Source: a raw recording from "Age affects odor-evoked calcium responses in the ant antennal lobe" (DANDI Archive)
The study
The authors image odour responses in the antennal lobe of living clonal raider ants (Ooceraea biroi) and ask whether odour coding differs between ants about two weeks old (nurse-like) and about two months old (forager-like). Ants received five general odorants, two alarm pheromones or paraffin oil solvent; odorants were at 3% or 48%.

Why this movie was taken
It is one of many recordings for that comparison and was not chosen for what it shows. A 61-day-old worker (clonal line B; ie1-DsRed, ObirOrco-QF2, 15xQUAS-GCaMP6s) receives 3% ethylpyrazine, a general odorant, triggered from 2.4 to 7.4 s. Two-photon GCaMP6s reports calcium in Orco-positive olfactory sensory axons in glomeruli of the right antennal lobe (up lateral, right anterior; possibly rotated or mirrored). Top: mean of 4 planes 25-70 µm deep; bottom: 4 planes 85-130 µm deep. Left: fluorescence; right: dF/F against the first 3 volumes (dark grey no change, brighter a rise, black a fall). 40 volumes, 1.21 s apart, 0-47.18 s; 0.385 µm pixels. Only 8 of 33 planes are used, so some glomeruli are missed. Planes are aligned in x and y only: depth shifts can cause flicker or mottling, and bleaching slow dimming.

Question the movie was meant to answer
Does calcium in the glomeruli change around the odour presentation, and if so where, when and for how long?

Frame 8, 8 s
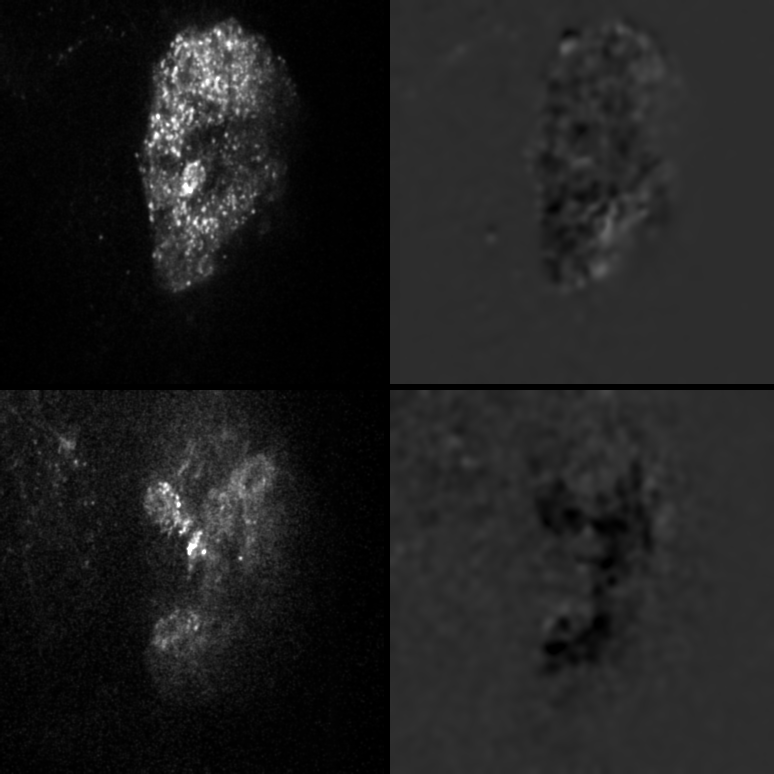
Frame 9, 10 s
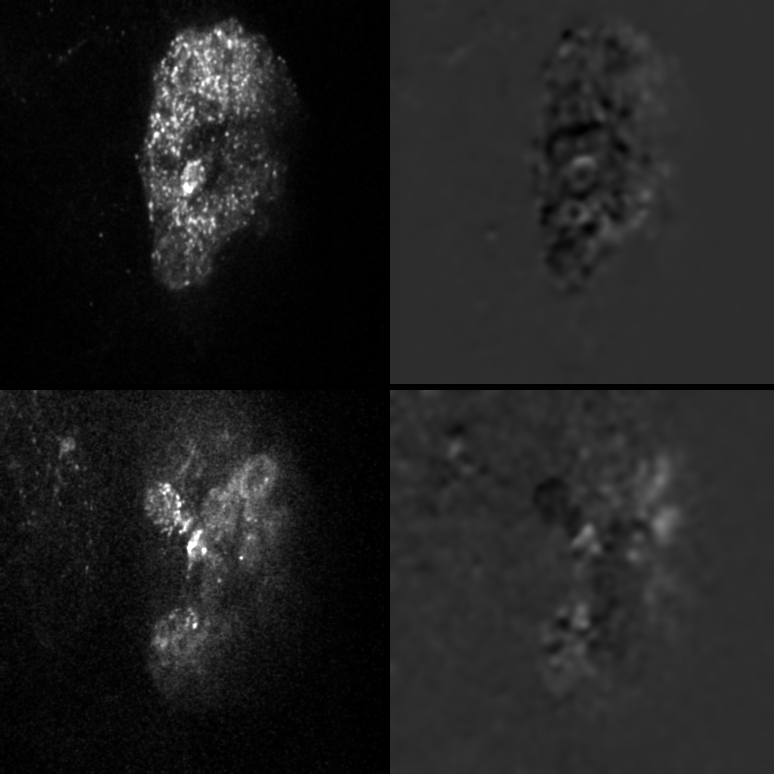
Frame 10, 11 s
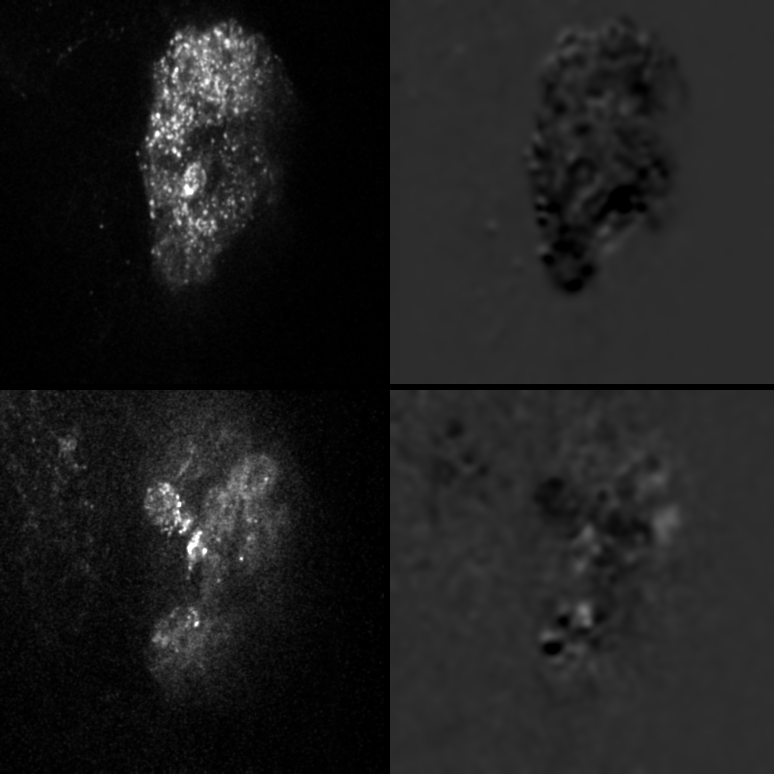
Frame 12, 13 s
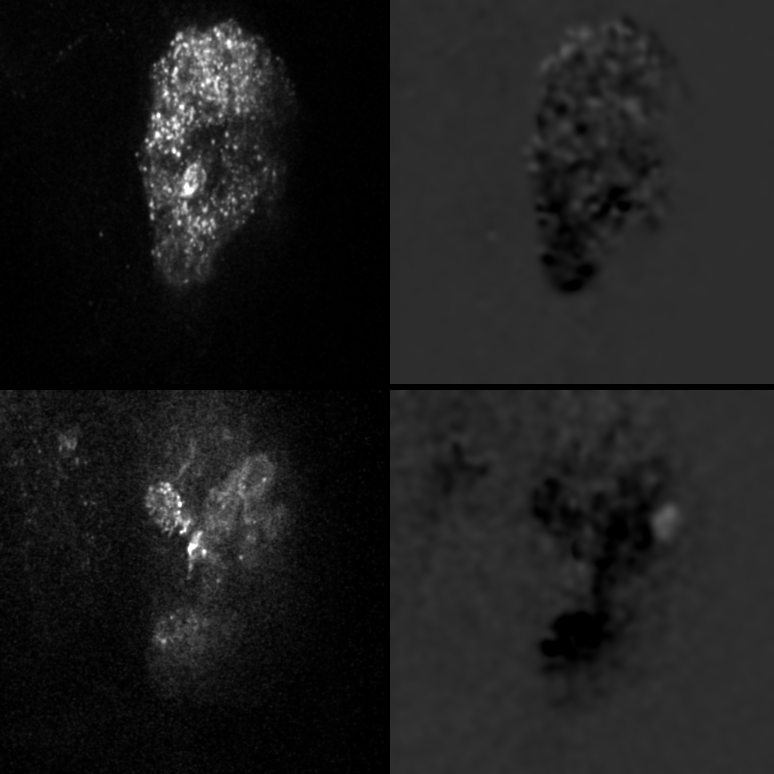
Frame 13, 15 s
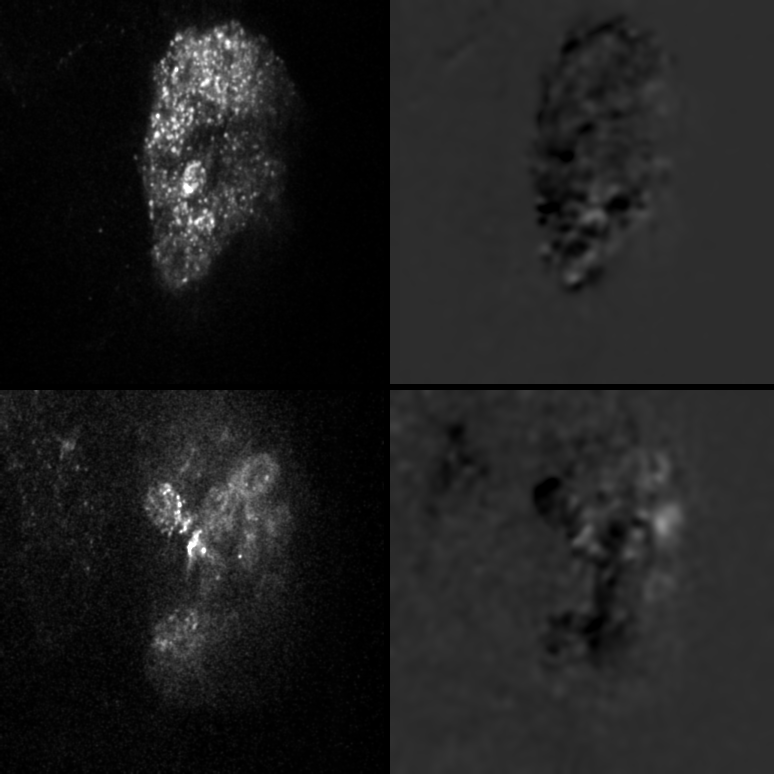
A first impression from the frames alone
One small axon population stays raised for the rest of the recording after a 5 s ethylpyrazine pulse. Frames: a compact spot about 10 µm across is faint at 8 s and clear at 10 s. It stays about 50-120% above baseline (notes' values) to 47 s, while the tissue around it falls and recovers. Comparison recordings cited in the notes: the corresponding place rose with ethylpyrazine in this ant and not with isopropanol. Established: GCaMP6s decay alone is too fast for a 40 s tail. Inference: odour may linger at the antenna or on the receptor, firing may continue, or calcium stores may contribute. A persistent input signal could let a forager-age ant keep track of a brief odour, but slow depth drift may add to the apparent duration.

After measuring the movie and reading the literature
Pyrazine pulse leaves one glomerulus bright to the end
After a five-second puff of ethylpyrazine, one small cluster of smell-nerve endings in an ant's brain stayed bright with calcium until the recording ended about 37 seconds later, and each of the four ethylpyrazine recordings examined (three old ants) had such a spot, although whether it is the same cluster in every ant, and whether odour still lingered, is not known.

What keeps this signal up is not shown: no solvent movie, odour measurement, full depth registration or electrical recording was available. What is seen is a small patch of olfactory axons that brightens after ethylpyrazine and stays bright to the end of the recording, in 4 of 4 movies from three 61-day-old clonal raider ants.

In the main movie a patch about 12 by 6 um at the anterior margin of the deep lobe rises weakly in the trigger window, jumps to 79% above baseline at 9.7 s and is 64% above it at 47 s, with surrounding tissue near zero. Because the patch was first picked from late frames, I repeated the choice using only frames 9-14, the authors' own peak window. It ranked first in the lobe in all four ethylpyrazine movies. Frames 31-40 were then +77, +65, +196 and +35%, with surrounds at 0, +8, -2 and -14%. Carried by registration alone, the main movie's place is raised in the same ant's second trial (+65% late) and flat with isopropanol (-1%). A second ant has its patch at a like position; a third has it elsewhere, so one shared glomerulus is supported in two of three ants.

Evidence against a clean plateau matters. Planes were aligned only sideways and averaged over depth, so drift can alter amplitude. In the second trial other deep tissue rose late to +76%, about as high as the patch, and the patch itself fell from about +120 to +60%; ant 3 also declined. The isopropanol movie has a different site that goes from +40 to +21%, so modest late rises are not exclusive to ethylpyrazine. A propionic acid response in a fourth ant is strong early and falls to about 20% over its dimming lobe.

GCaMP6s decay alone is too quick (established knowledge). Continued firing, stored calcium, or odour remaining at the antenna and driving a sensitive receptor would all fit. A role in letting foragers keep track of odour is untested, since no young ants or behaviour were examined.

The source paper scores ethylpyrazine by peak and number of responding glomeruli, and follows time courses only in six alarm-responsive glomeruli that ethylpyrazine does not activate; its figures and data tables could not be seen. In flies, 5 s odours already give axon-terminal calcium lasting about 40-90 s, partly from internal stores. The result is therefore a repeatable new case of a known kind, and odour delivery must be measured before it is called neural persistence.

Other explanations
1) Depth drift, about 10% as main cause. For: x-y alignment only; motion components alone explain 43-60% of spot variance; in trial 2 of the same ant other deep tissue rose late to +76%, nearly equal to the spot's +79%, so there the late value alone is no outlier. Against: 4 of 4 timing and rank, flat or falling surrounds in 3 of 4 movies, step survives components. 2) Lingering odour, about 40%. For: delivery unmeasured; ethylpyrazine is not very volatile (inference). Against, weakly: some other early sites fade, e.g. trial 2 +43 to +5% and ant 2 +33 to +13%, but these are smaller, may be motion, and a high-affinity receptor could outlast them. 3) GCaMP6s decay alone: unlikely (established knowledge); late/peak 0.90 in main, though 0.52 in trial 2 and 0.69 in ant 3 show real decline. 4) Valve or air-flow response: isopropanol gives none at the place; unlikely. 5) Forager memory trace: no young ants, no behaviour; untested.

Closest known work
Nearest: PMC3226658 (opened at passages): fly sensory-neuron axon terminals, 5 s odour gives calcium lasting about 40-90 s, with a delayed component needing intracellular stores. Same compartment, pulse length and time scale; differs in species, aequorin signal, odours, and not a single glomerulus. What is left as new is only the case: ethylpyrazine, a clonal raider ant, one glomerulus-sized patch. Others: PMC5960692 (opened): median 27% of fly receptor-neuron responses are 'prolonged', but most positive ones return within the 20 s recording. PMC2841603 (opened at passages): Camponotus projection neurons, some prolonged tonic responses, return over several seconds. PMC4994068 (opened at passages): sustained peripheral firing after intense odour; seconds only. PMC11265976 (opened): same data, slow PGb decline to 3-hexanone. The 2023 clonal raider ant imaging paper (PMC10334690 from memory) was not in the open collection, so it may hold this.

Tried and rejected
Display, projection or averaging: the rise is in the fluorescence panels, not only dF/F. The panels average 4 planes 15 um apart, so depth movement could create or distort a spot in one movie, and one patch could mix glomeruli at different depths; it does not readily give the same timing and first rank in 4 of 4. The 47 s clip is the whole recording, so the end of the signal is unseen. Circular choice of the spot: redone with frames 9-14. AGAINST or mixed: ant 2's spot is elsewhere. In trial 2 the spot falls from about +120% to +60% and the late lobe maximum is +76%. Ant 3 declines from +66% to +28%. The isopropanol movie's own first-ranked site, elsewhere, goes +40 to +21%, and a second +21 to +27%, so weak late rises, from motion or response, occur without ethylpyrazine. In main a second site keeps +22 to +20%, with a minimum of -12%. Propionic acid: first-ranked site +64% then -10% in raw values, but with its lobe median at -28% and repeated motion drops, so about +20% over the lobe late; its baseline had to be changed for a motion drop in frame 3. The automatic isopropanol peak in a check fell on another structure, hence the grid and registered transfer. Shallow panels: scattered changes consistent with motion. The 2026 preprint on spontaneous ant activity had no usable text.

